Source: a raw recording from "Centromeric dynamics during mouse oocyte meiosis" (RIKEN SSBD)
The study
A collection of confocal time-lapses of mouse oocytes, made to study SUMO, PIAS ligases, Sgo2 and PP2A in relation to centromeres, and centromeric cohesion, during meiosis.

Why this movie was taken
It is one of several recordings of oocytes expressing mEGFP-PIAS1; the file name suggests a localization series for Fig. 1B. It was not selected for what it shows and may be uneventful. No drug or other perturbation is stated. Left: fluorescence, maximum projection of 17 planes 1.5 µm apart, so depth is lost and overlapping signals may lie at different heights. Green is mEGFP-PIAS1; magenta is not named but is probably H2B-mCherry (chromosomes). Right: transmitted light, middle plane only. 0.128 µm per pixel; each panel is 33 µm wide, so only part of the oocyte is seen. 216 frames about 3.01 min apart, 0 to 647 min; 118 are missing and black. The starting stage is not recorded. Whole-field jumps are probably microscope re-centring. Images are smoothed, gamma 0.8, with fixed contrast per channel; bleaching is uncorrected, so slow dimming is ambiguous.

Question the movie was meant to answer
Where is mEGFP-PIAS1 relative to the magenta signal, and does its distribution change over time?

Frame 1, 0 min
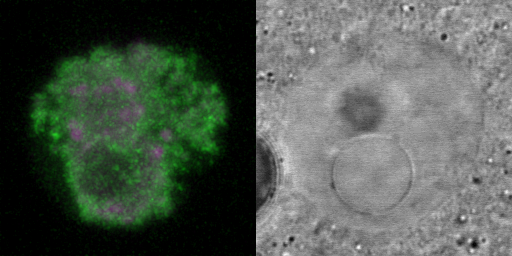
This mouse oocyte is still in prophase I: its large nucleus, the germinal vesicle, is intact, and no condensed bivalents or spindle region can be seen. In transmitted light the nucleus is a smooth area about 26 µm wide within granular cytoplasm. It holds a round nucleolus about 10 µm across and a darker body that may be a second, out-of-focus nucleolus.

Oocytes generally hold this arrest by keeping CDK1 activity low. When released, the envelope breaks down, chromosomes condense, a spindle forms, and homologues separate while centromeric cohesin is protected by Sgo2-PP2A. PIAS1 is a SUMO E3 ligase, so its location limits which nuclear or chromosomal proteins it might help modify. The movie asks whether it stays with chromatin once the nucleus opens.

For now, mEGFP-PIAS1 is concentrated in the nucleus and weak in cytoplasm. It is patchy, with a ragged outline that leaves some nucleoplasm beside the large nucleolus nearly empty, and it is dimmer over the nucleolar interior. The magenta marker, probably H2B, forms scattered patches, several beside the nucleoli, consistent with heterochromatin clusters. PIAS1 is not obviously enriched there; its brightest patches lie mostly elsewhere, although projection prevents firm colocalization. The oocyte's competence to resume meiosis cannot be judged yet.

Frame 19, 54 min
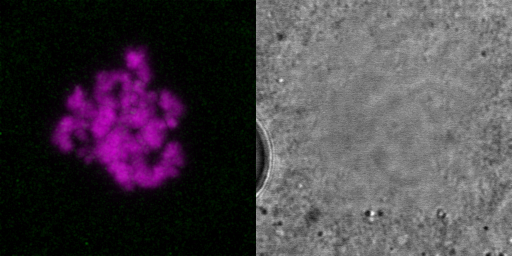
The oocyte has resumed meiosis I and gone through germinal vesicle breakdown, settling its competence to do so. At 21 min the nucleus and nucleolus were still intact; by 51 min both have gone, leaving a smooth, granule-poor region around the chromosomes. The exact moment falls in the unrecorded gap. Rising CDK1 activity probably drove lamina disassembly, nucleolar dissolution and chromosome condensation.

The chromosomes now form a lobed cluster about 17 µm across. The H2B-like marker is much brighter, probably because chromatin has compacted, perhaps with added reporter accumulation. No metaphase plate has formed, so this looks like prometaphase I, although the spindle is not visible.

mEGFP-PIAS1 has almost vanished from the chromosome region. A weak residue still lies over the chromosomes, about twice the level beside them, and fades from 51 to 54 min, so most of the nuclear pool did not stay on chromatin. The surrounding cytoplasm, nearly dark before breakdown, is now faintly brighter, as expected if the pool was released into a volume more than tenfold larger; degradation of part of it remains possible. Gradual bleaching is a poor sole explanation, since nuclear PIAS1 dimmed only slightly by 21 min. A small centromeric pool cannot be excluded.

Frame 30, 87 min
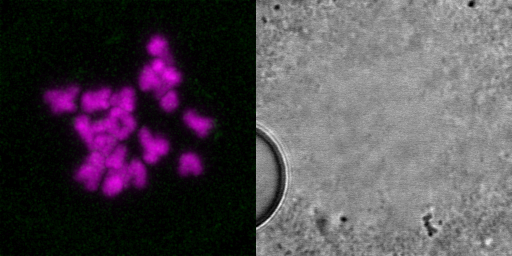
The chromosomes have resolved from a lobed mass into compact bivalents, several now standing alone with dark gaps between them, so meiosis I is still in prometaphase. The H2B-like signal has smoother edges and is somewhat brighter, consistent with further condensin-driven compaction. Some bodies are forked or lobed, as expected of homologues still joined by chiasmata and arm cohesion, but overlap in the projection prevents a reliable count of the 20 bivalents.

The group has also spread from about 17 to 22 µm across, with outliers on several sides and no plate. In other mouse oocyte studies, growing microtubule arrays push chromosomes outward before they congress; that is probably happening here, although microtubules are unlabelled. The granule-poor zone persists around them, fitting an organelle-excluding spindle region.

The weak mEGFP-PIAS1 residue that lay over the chromosomes at 54 min has fallen by more than half and is now hardly above the surrounding cytoplasm, so the last of the nuclear pool has left chromatin or been lost. Faint wisps beside the chromosomes barely exceed noise, and no paired foci mark centromeres, so any bound pool is below detection.

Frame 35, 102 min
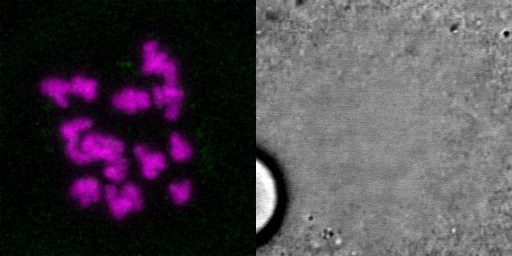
The bivalents are still being pushed and pulled individually in prometaphase I, with no plate yet. Most of the change comes after 90 min: the packed middle of the group opens, leaving wide chromatin-free gaps, while the outer extent stays near 20-23 µm. This is therefore mainly internal redistribution rather than further outward spread. In other mouse oocyte studies, bivalents move to the surface of the growing microtubule mass and form a belt before stable biorientation. The emptier interior could be an early stage of that, but projection hides depth and the spindle is unlabelled.

Several bivalents now show V-shaped or bent outlines, which fits homologues linked by chiasmata, though touching neighbours could look similar. None can be shown to be stretched between poles.

mEGFP-PIAS1 remains undetected as distinct chromosomal or centromeric foci. Faint wisps lie off the chromosomes, near the margin of the group; they are too weak to assign to spindle poles or any other structure.

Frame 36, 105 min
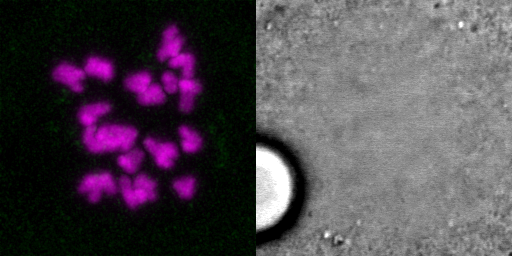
The bivalents are still shifting individually in prometaphase I, with no plate yet. The chromosomes and the large refractile droplet, probably injection oil, moved about 2 µm together, so that displacement belongs to the oocyte or stage. Once it is discounted, most bivalents kept their neighbours and changed relative position by only about 1 µm or less. A small outlier drew slightly toward the group, while one upper bivalent shifted slightly outward, so there is no shared direction that would indicate congression.

A broad upper body now appears as two touching bodies, and part of the adjacent chain has become distinct. Transient kinetochore-microtubule attachments and motor forces on the arms could jostle or rotate bivalents this way. The split more likely reflects overlapping bivalents sliding apart, or one bivalent turning, than homologue separation, although a change in viewing angle could contribute.

mEGFP-PIAS1 still shows no chromosomal or centromeric foci. Its faint off-chromosome wisps shift with the chromosomes and keep roughly their places relative to them, so they are probably real material in the cytoplasm rather than pure noise, although they cannot be assigned to a structure.

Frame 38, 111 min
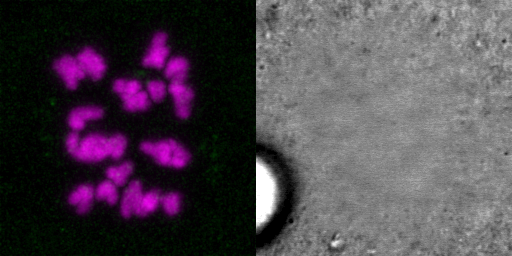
The bivalents are still being moved individually in prometaphase I, with no plate. After allowing for the roughly 1.5 µm shift shared with the droplet, local neighbourhoods change while the group stays about 24 µm long. A broad lower body resolves by 108 min into two bodies that remain apart. They are probably neighbouring bivalents sliding apart or turning; only one local split, without coordinated poleward movement, argues against anaphase.

Elsewhere bivalents come together: the uppermost left pair closes its gap while shifting about 2 µm outward, and a bivalent on the opposite flank joins its inner neighbour. The chromosome-free band across the middle widens slightly. This mixture fits unbalanced microtubule and motor forces before stable biorientation, although attachments are unlabelled.

mEGFP-PIAS1 remains undetected on chromosomes. Faint off-chromosome patches on one flank and between upper bivalents recur again in roughly the same relative positions, so they may be real cytoplasmic accumulations or autofluorescent material.

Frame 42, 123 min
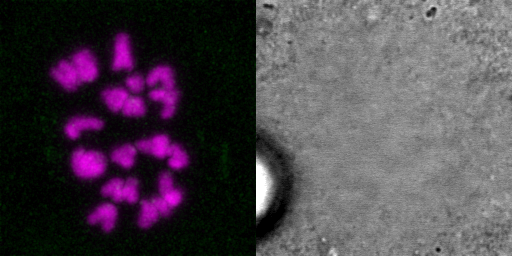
Individual bivalents are still turning and exchanging neighbours in prometaphase I, with no plate, and the largest moves come after 117 min. The uppermost bivalent leaves its neighbours on one flank and moves about 3 µm toward the opposite pair. In the middle, the end lobe of a broad mass separates by 123 min and joins the chain across the gap, leaving a bright, round body, probably overlapping bivalents. Such partner switching fits short-lived microtubule attachments and motor forces on the arms. The ends of the group drift in opposite directions, hinting at a partial turn, but the upper pair hardly moves, so this is not rigid rotation. The group reaches about 26 µm long and stays about 18 µm wide, giving no sign of congression.

mEGFP-PIAS1 still forms no distinct chromosomal foci. The patch between upper bivalents fades after 114 min, while faint patches remain on both flanks; their opposed positions could suggest spindle poles, but autofluorescence is equally possible.

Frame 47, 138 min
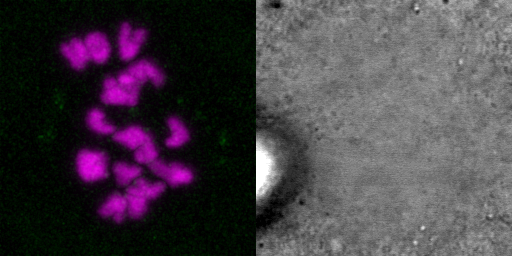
The bivalents are still rearranging in prometaphase I, but some have now moved into the empty interior. The droplet and several chromosomes share a shift of about 2 µm, which is not chromosome motion. Beyond that, the bivalents on one upper flank draw inward onto the neighbouring cluster, and others fill the gap in the lower half. A curved bivalent stands alone on the flank, probably released from the adjacent chain, while the bright round body lags by about 2 µm. The uppermost bivalent opens into a V, fitting homologues held by a chiasma that have turned or are under tension. The group remains about 26 by 17 µm, so this is local inward movement without a plate; changing microtubule attachments probably drive it.

mEGFP-PIAS1 is still not enriched on chromosomes. The off-chromosome patches look slightly clearer, and one flank patch roughly follows the shared shift, supporting real material over noise. Patches on opposite flanks remain compatible with spindle poles, but their scatter and possible autofluorescence prevent assignment.

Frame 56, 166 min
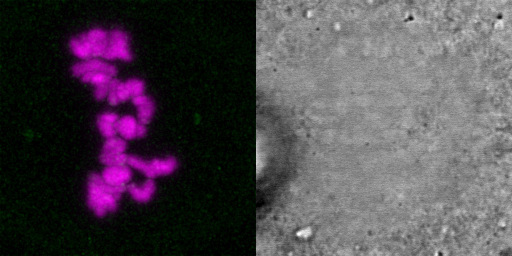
The bivalents are congressing in meiosis I: a scattered group has become a narrow, curved column, mostly about 7-8 µm across and still about 25 µm long. Movement is modest up to 147 min: the V-shaped bivalent closes up on the upper pair and the lone curved one edges inward. Most of the gathering falls in the unrecorded stretch between 147 and 160 min, so individual paths through it are uncertain. At 160 min the column already exists, with one bivalent standing apart beside its upper end; by 166 min that one has joined. One elongated body, perhaps two overlapping bivalents, and a curved neighbour still project from one side. This is late prometaphase, without a tight metaphase plate or homologue separation.

mEGFP-PIAS1 is still undetected on chromosomes, but the faint flank patches tighten into a compact spot on each side by 144-147 min, about 21 µm apart, before the column forms, and remain at that spacing to 166 min. The column lies roughly midway between them and across their axis, which strengthens the spindle-pole interpretation: in mouse oocytes MTOC fragments merge into two poles [PMC4501430], while kinetochore attachments and motors centre the bivalents. Without a tubulin or pole marker, autofluorescent pole-associated material remains possible.

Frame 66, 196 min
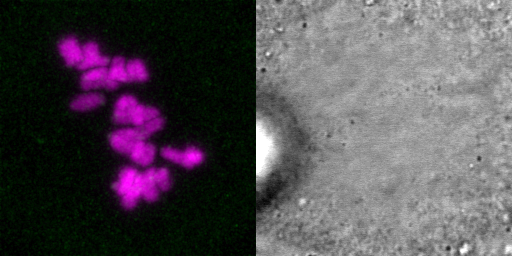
The bivalents are still competing for alignment in late prometaphase I. The column has not tightened into a plate: it stays about 24 µm long and has loosened into upper, middle and lower clusters. Meanwhile the curved bivalent opens out by 181 min and ends up within the lower cluster. The long, bent body stays off the column toward one presumed pole; its gap widens by 187 min, then narrows again. On the opposite flank, a dim oval body slips out from the upper cluster and stands alone by 196 min. Unbalanced or still-changing kinetochore attachments probably account for this, although several bivalents now lie lengthwise across the column, as expected when homologues are pulled toward opposite poles.

mEGFP-PIAS1 remains undetected on chromosomes. Both flank spots persist to 187 min, 21-22 µm apart, and the line joining them tilts about 10°. The column tilts the same way by 196 min, favouring a turning spindle with pole-associated spots. By then one spot is very faint and the other is lost, perhaps out of the imaged depth.

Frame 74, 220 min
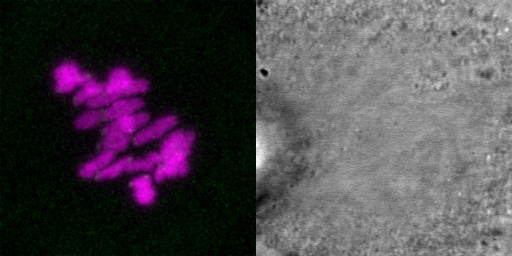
The bivalents are coming under tension along a shared axis in late prometaphase I. At 196 min most were broad, lobed bodies. From 205 min several lengthen, and by 220 min many are slender, nearly parallel rods, some about 6 µm long, tilted like the line between the presumed poles. This fits bioriented homologues pulled apart but still held by chiasmata and arm cohesion.

Alignment remains incomplete. A body, probably from the end of the upper cluster, stands about 3 µm further out at 205 min, then returns onto the column by 220 min. The bent outlier joins the lower cluster, but this lies toward one presumed pole, and another body protrudes at the bottom. Attachments are probably still being corrected, with no homologue separation.

mEGFP-PIAS1 shows no broad chromosomal enrichment, and the flank spots remain lost. However, very faint specks now overlap some bivalent tips, one recurring from 205 to 220 min. Mouse centromeres lie near chromosome ends, so a weak centromeric pool is possible but unproven.

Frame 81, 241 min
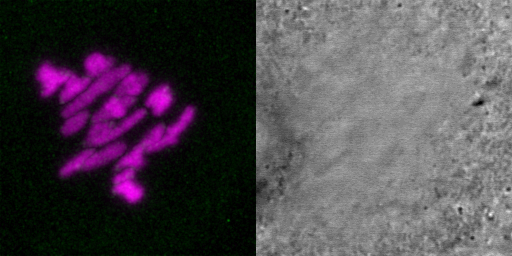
The bivalents are being drawn further into line along the presumed spindle axis, still in late prometaphase I. The upper rods swing from about 15-20° to about 35° of tilt, while the column's own long axis hardly turns. They now lie closer to perpendicular across it, as expected if paired kinetochores face opposite poles. Several outlines are longer and thinner, about 8-9 µm, although some may be two bivalents overlapping end to end.

The broad lower cluster remains until 226 min, then by 235 min has opened into a stepped chain of slender bodies. A compact oval bivalent, probably from that cluster, stands off to one side and stays there. Two lower rods meet in a V at 235-238 min, then close up. The group remains about 23 µm long, so neither a tight plate nor homologue separation is seen; attachments probably still differ among bivalents.

mEGFP-PIAS1 still lacks broad chromosomal enrichment. Faint specks recur near some bivalent ends, including the V's tips at 238 min, compatible with centromeres but close to noise.

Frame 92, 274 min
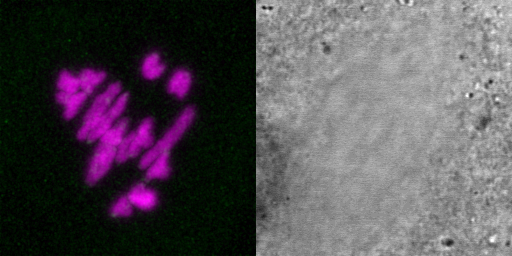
The spindle axis is probably still turning, and some bivalents are losing alignment late in prometaphase I. Rods that lay about 35° from horizontal at 241 min are at roughly 45° by 262 min and 50-58° by 274 min. Because neighbouring bivalents turn together, rotation of their shared microtubule scaffold is more likely than individual reorientation. The chromosome column turns much less, so the rods no longer cross it quite at right angles.

The oval outlier has become two touching bodies by 262 min, then two separate bodies about 4 µm apart. They move apart mostly across the rod axis and each is nearly as large as the original, so overlapping bivalents moving apart fit better than homologue separation. The lowest pair also detaches from its neighbour, suggesting that kinetochore attachments there remain unbalanced. Other rods, still 8-10 µm long, appear stretched but intact.

mEGFP-PIAS1 still shows no broad chromosomal enrichment. Pale specks over several bivalents and some tips are slightly easier to see, but they are not clearly paired and cannot be assigned to centromeres.

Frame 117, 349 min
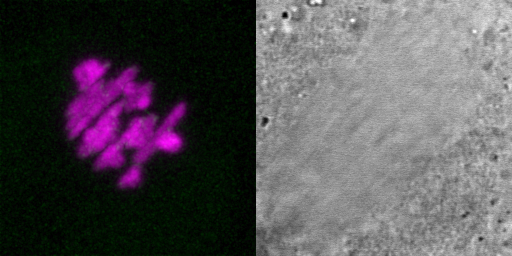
The bivalents are now gathering into a more compact band across the spindle, though this is still late prometaphase I. The main group shortens from about 21 to 17 µm and lies nearly perpendicular to the rods. Both outliers return. One stretches into a rod by 286 min, supporting its identity as a whole bivalent, and is no longer separate by 298 min. The other congresses in view: its gap to the band narrows from about 9 µm at 298 min to 6 µm at 304, 4.5 µm at 310 and 1 µm at 316 min, and it has merged by 322 min. A bright body near one presumed pole moves several micrometres to the middle by 298 min, then protrudes on the other side.

Kinetochore attachments are probably being corrected and balanced one by one. Rod tilt has settled near 45-50°, and transmitted light now shows parallel streaks along an elongated granule-poor zone, independently supporting this spindle axis. No homologue separation is seen.

mEGFP-PIAS1 is still faint, but its specks now clearly belong to the chromosomes: at 325-349 min more than twenty lie on chromatin and almost none in the cytoplasm around it, with some at rod tips. This supports a weak chromosomal pool; a centromeric site is plausible but unproven.

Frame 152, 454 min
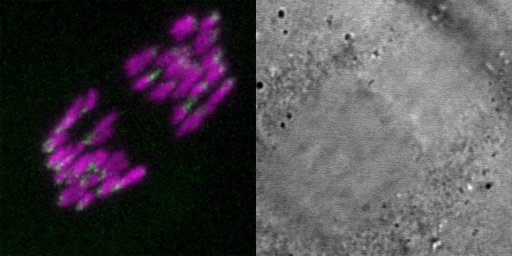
The oocyte has entered anaphase I: homologues have separated into two chromosome groups with no laggard visible between them. Up to 427 min the bivalents were still one band; the lowest outlier had by then joined it, while a compact body remained beside it. By 454 min the group centres lie about 17 µm apart along the earlier 45° rod axis, confirming it as the spindle axis. Separase has probably cleaved arm cohesin, releasing chiasmata while Sgo2-PP2A protects cohesin at sister centromeres; the trigger falls in the gap. One group now lies near the cell surface. A faint boundary crosses the midzone in transmitted light, perhaps an early cleavage furrow.

mEGFP-PIAS1 foci form before this, on bivalents that are still joined. They strengthen steadily from 382 min, and at 394-427 min more than thirty stand out, several at rod ends; the compact body carries one on each pole-facing side. Recruitment therefore began before anaphase and did not wait for homologues to part. Cytoplasmic signal stays flat from 385 to 427 min, so more reporter alone explains it poorly. By 454 min the chromosomal signal is about 2.5 times that at 427 min, and falling CDK1 activity might add to this later step. Many foci lie at poleward ends, where mouse centromeres should lead, strengthening the centromeric interpretation. Others lie within or between chromosomes, so projection and the absence of a centromere marker leave exclusive centromeric binding unproven.

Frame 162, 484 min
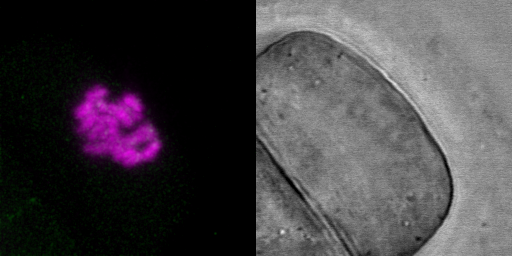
The oocyte completes homologue segregation and forms its first polar body. The chromosome groups move from about 17 µm apart at 454 min to 22 µm at 460 min, then to at least 26 µm at 469 min, more slowly, probably through spindle elongation and kinetochore pulling. By 457-460 min a deep cleft flanks the outer group, probably made by an actomyosin ring, and by 484 min a continuous boundary encloses a flattened polar body about 17 µm thick. One oocyte-side chromosome trails its group at 469 min; its fate is unknown because that set has left the field.

mEGFP-PIAS1 foci cap the poleward ends of many chromosomes in both groups at 460 min, even on trailing rods. Centromeres should lead there, so pericentromeric binding is now well supported, though still without a centromere marker. By 484 min the polar-body chromosomes have clumped, still condensed, into a knot about 11 µm wide, probably as the spindle collapses. PIAS1 is only faintly speckled there: its signal on this set halves between 469 and 484 min while the H2B-like signal holds, and the polar-body cytoplasm dims as well. The oocyte set, imaged equally up to 469 min, kept its PIAS1, so release into a depleted polar-body pool is more likely than bleaching or loss of focus.

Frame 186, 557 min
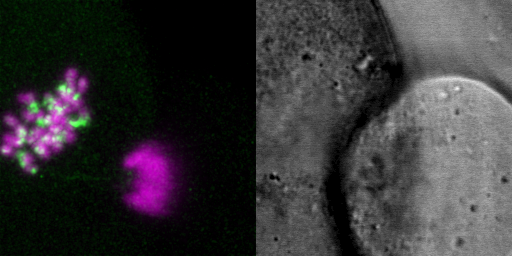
The oocyte has entered meiosis II without rebuilding a nucleus: its retained chromosomes, back at the edge of the field from 554 min, are condensed and partly resolved into single bodies. The visible part of their group, about 14 by 8 µm at 557 min, lies close beneath the cortex facing the polar body. It is not a tight plate, so prometaphase II is likely, and rising CDK1 activity probably keeps the chromatin condensed.

The polar-body chromatin takes another course. Its lobes look blurred from 491 to 518 min, but the H2B-like signal also drops by about a quarter, so partial loss of focus may contribute. Once brighter again at 533 min, it compacts into a smooth crescent by 554 min, its projected area falling from about 80 to 48 µm², perhaps through spindle loss and chromosome clustering.

mEGFP-PIAS1 marks many oocyte foci, nearly three times stronger relative to chromatin than just after anaphase, so pericentromeric binding has grown rather than merely persisted. The polar-body chromosomes keep only a few weak specks, still visible at 533-539 min and lost by 554 min, and their cytoplasm is dimmer, favouring release or depletion. A faint PIAS1 patch lies inside the polar body by 533 min and sits against the crescent's hollow at 554 min, when a thin PIAS1 thread also crosses the cell boundary toward it: possibly a spindle or midbody remnant.

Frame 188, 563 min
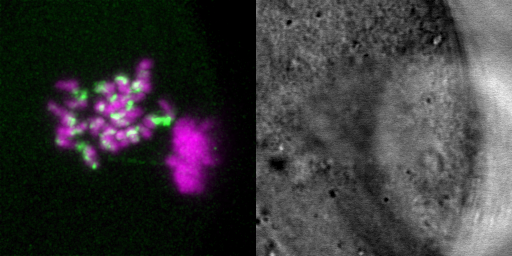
The oocyte's meiosis II chromosomes are in a looser prometaphase-like arrangement, still without a plate. The group broadens to about 16 by 13 µm, separating many short rods and paired bodies, probably dyads. Early spindle assembly could push them apart. However, the polar body now overlaps the oocyte's outline in transmitted light, and its chromatin changes from a crescent to a lobed block, so the oocyte has probably turned. Some apparent spreading, and the chromatin groups' closer approach, may therefore come from the new view; the polar-body chromosomes need not have decondensed or reorganised.

mEGFP-PIAS1 persists as compact foci at ends of rods or between adjoining bodies, where the joined pericentromeres of telocentric sister chromatids should lie. This strengthens the pericentromeric reading. One bright bar, about 2.5 µm long, bridges separated bodies and could be stretched pericentromeric chromatin or overlapping foci.

Polar-body chromatin still has no comparable foci. The faint thread toward it persists, favouring a real midzone or midbody remnant, although its identity remains unproven.

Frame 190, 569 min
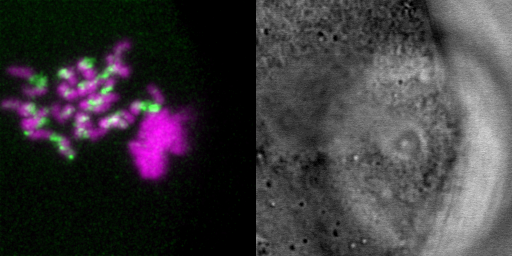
The oocyte's meiosis II chromosomes keep opening out in a prometaphase-like state, with no plate. Their group widens steadily from about 16 to 20 µm, mainly toward and away from the polar body, while most dyads keep their neighbours and central ones separate into roughly parallel rods. Spindle growth could spread them. However, polar-body chromatin also shifts about 2-3 µm toward them and changes outline, while the polar body shows a clearer notch against the oocyte. Continued turning therefore probably explains much of the change.

mEGFP-PIAS1 foci travel with individual chromosomes, supporting stable chromosomal attachment. The bright bar remains two adjoining lobes linking the same body and rod, so chance overlap is less likely but a stretched pericentromere is unproven. A rod on the far side carries foci near both ends; one telocentric dyad should have one pericentromeric end, so it may be two overlapping dyads.

Polar-body chromatin still lacks clear foci. The faint thread fades and is essentially lost by 569 min, perhaps by disassembly, bleaching or leaving the imaged depth.

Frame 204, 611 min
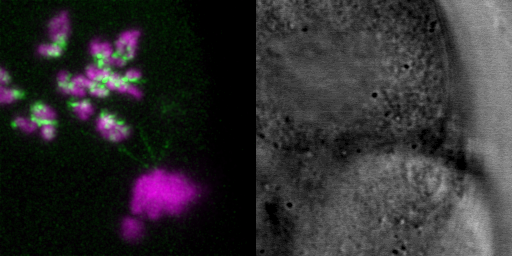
The oocyte's meiosis II chromosomes still have no plate, but their arrangement has changed from slender, roughly parallel rods to several thicker clusters separated by wide gaps. At 599 min they still lie in rows, spaced further apart than before, so most of the regrouping falls between 599 and 611 min and individual dyads cannot be followed. Microtubules may have regrouped them, but the polar body also swings to a new position beside a clearer cleft, so some rods may simply now be seen end-on.

mEGFP-PIAS1 remains on these chromosomes as foci and short bars. By 584 min the bright bar and its two attached bodies stand apart from other chromosomes as one unit, favouring a dyad with stretched pericentromeres over chance overlap. That unit then drops out of view: at 599 min a bright PIAS1 focus remains over about half the former H2B-like signal, and by 611 min only a faint PIAS1 patch is left, without detectable histone. Losing both signals, it has probably turned and moved out of the imaged depth rather than released PIAS1.

Polar-body chromatin is a smoother block with a small lobe beside it, still without clear foci. Faint PIAS1 threads reappear by 599 min and fan from its edge across the cell boundary, so their earlier loss was not lasting disassembly of the whole structure. Midbody microtubules or histone-poor DNA threads are possible.

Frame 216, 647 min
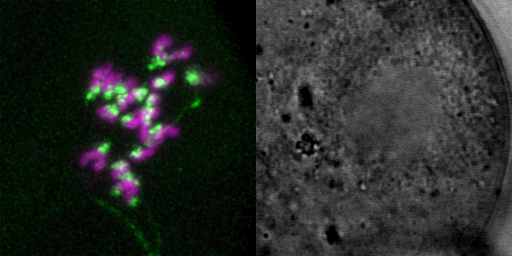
The oocyte ends the recording in a prometaphase II-like state, with single dyads resolved but no plate. By 641 min they ring an open centre about the size of the granule-poor zone; by 647 min one flank has moved inward by 2-3 µm, partly filling it, while the lower cluster drifts away. Several dyads point their mEGFP-PIAS1-marked ends inward and their arms outward. One forms a V with PIAS1 at one end, as expected of telocentric sisters with parted arms and joined pericentromeres. Spindle microtubules probably hold kinetochores while motors push arms outward, although changing view contributes.

PIAS1 remains compact and end-enriched, the strongest support yet for a pericentromeric location. Its net history is nuclear before breakdown, barely detectable through early prometaphase I, then gradually chromosomal: faint on bivalents in late prometaphase I, distinct before anaphase I and brightest in meiosis II.

Long PIAS1 threads toward the polar body persist without detectable histone. At 623 min some converge near the cell boundary, short of polar-body chromatin, favouring a midbody remnant over DNA. Outside the group, where only a faint PIAS1 patch was seen at 614-623 min and a short bent streak at 632 min, a strong focus over dim chromatin stands at 647 min, probably an outlying dyad back within the imaged depth. The short thread near it remains unexplained.

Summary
This oocyte completes meiosis I and enters meiosis II. At 0 min it is in prophase arrest with an intact nucleus. Between 21 and 51 min the nucleus breaks down, probably through rising CDK1 activity, and chromosomes condense. Bivalents disperse and exchange neighbours until about 147 min, as expected of unstable microtubule attachments. By 160 min they gather into a column, and from about 205 min many stretch into parallel rods, homologues pulled oppositely but still joined. Outliers persist for hours while attachments are probably corrected; one is seen closing a 9 µm gap to the band between 298 and 322 min.

Homologues separate between 427 and 454 min, probably when separase cuts arm cohesin while Sgo2-PP2A protects centromeric cohesin. The polar body is enclosed by 484 min. The retained chromosomes stay condensed and, from 554 to 647 min, resolve into dyads without a plate, resembling prometaphase II. Polar-body chromatin instead clumps. The spindle, CDK1 and cohesin are not labelled, so their roles come from other work.

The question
The movie answers this partly: the redistribution is clear, the exact chromosomal site less so. At 0 min, mEGFP-PIAS1 fills the nucleus in patches without clear enrichment on H2B-like chromatin. After breakdown a weak residue on chromosomes fades by 87 min while the cytoplasm brightens slightly, as expected of release and dilution. PIAS1 then stays barely detectable through early prometaphase I (111 min). Faint specks gather on bivalents from about 205 min, are clearly chromosomal by 325-349 min, and become distinct foci, some at rod ends, on still-joined bivalents at 394-427 min. They are about 2.5 times stronger at 454 min and cap many poleward ends at 460 min. At 647 min they mark dyad ends and the joined end of a V-shaped dyad, strongly suggesting pericentromeres. Missing frames hide some transitions, and without a centromere marker and with depth projected, exclusive centromeric binding is unproven. This is one oocyte expressing tagged protein, though a second oocyte of the series shows the same order.

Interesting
1. PIAS1 foci build up on intact bivalents over an hour or more before anaphase I, then jump across it. In a second oocyte they also precede homologue separation. A fall in CDK1 activity at anaphase therefore cannot explain their start, though it might explain the jump; slow recruitment as bivalents stretch, or a new binding partner, could start it. Cytoplasmic signal is flat from 385 to 427 min, so rising expression alone is a poor explanation. Test by holding oocytes in metaphase with non-degradable securin, relaxing tension with a low nocodazole dose, and measuring endogenous PIAS1 with a centromere marker.

2. Polar-body chromosomes lose PIAS1 while oocyte chromosomes gain it. Both sets carried similar foci at 454-460 min; the polar-body signal halves between 469 and 484 min with steady H2B-like signal, whereas oocyte foci are nearly three times stronger by 557 min. Release into a depleted pool is likely; bleaching is a poor explanation. Confidence is fairly high for the loss, lower for its cause. Test with fixed, unbleached oocytes stained for endogenous PIAS1 and SUMO, and by FRAP in both cells.

3. PIAS1 threads without detectable histone extend toward the polar body (554-647 min), after a faint patch inside it from 533 min, and a short thread lies beside an outlying dyad at 647 min. The long ones are probably midbody remnants. Their recurrence is convincing, their identity is not. Test with tubulin, DNA and PICH labels, and with mEGFP alone as a control.

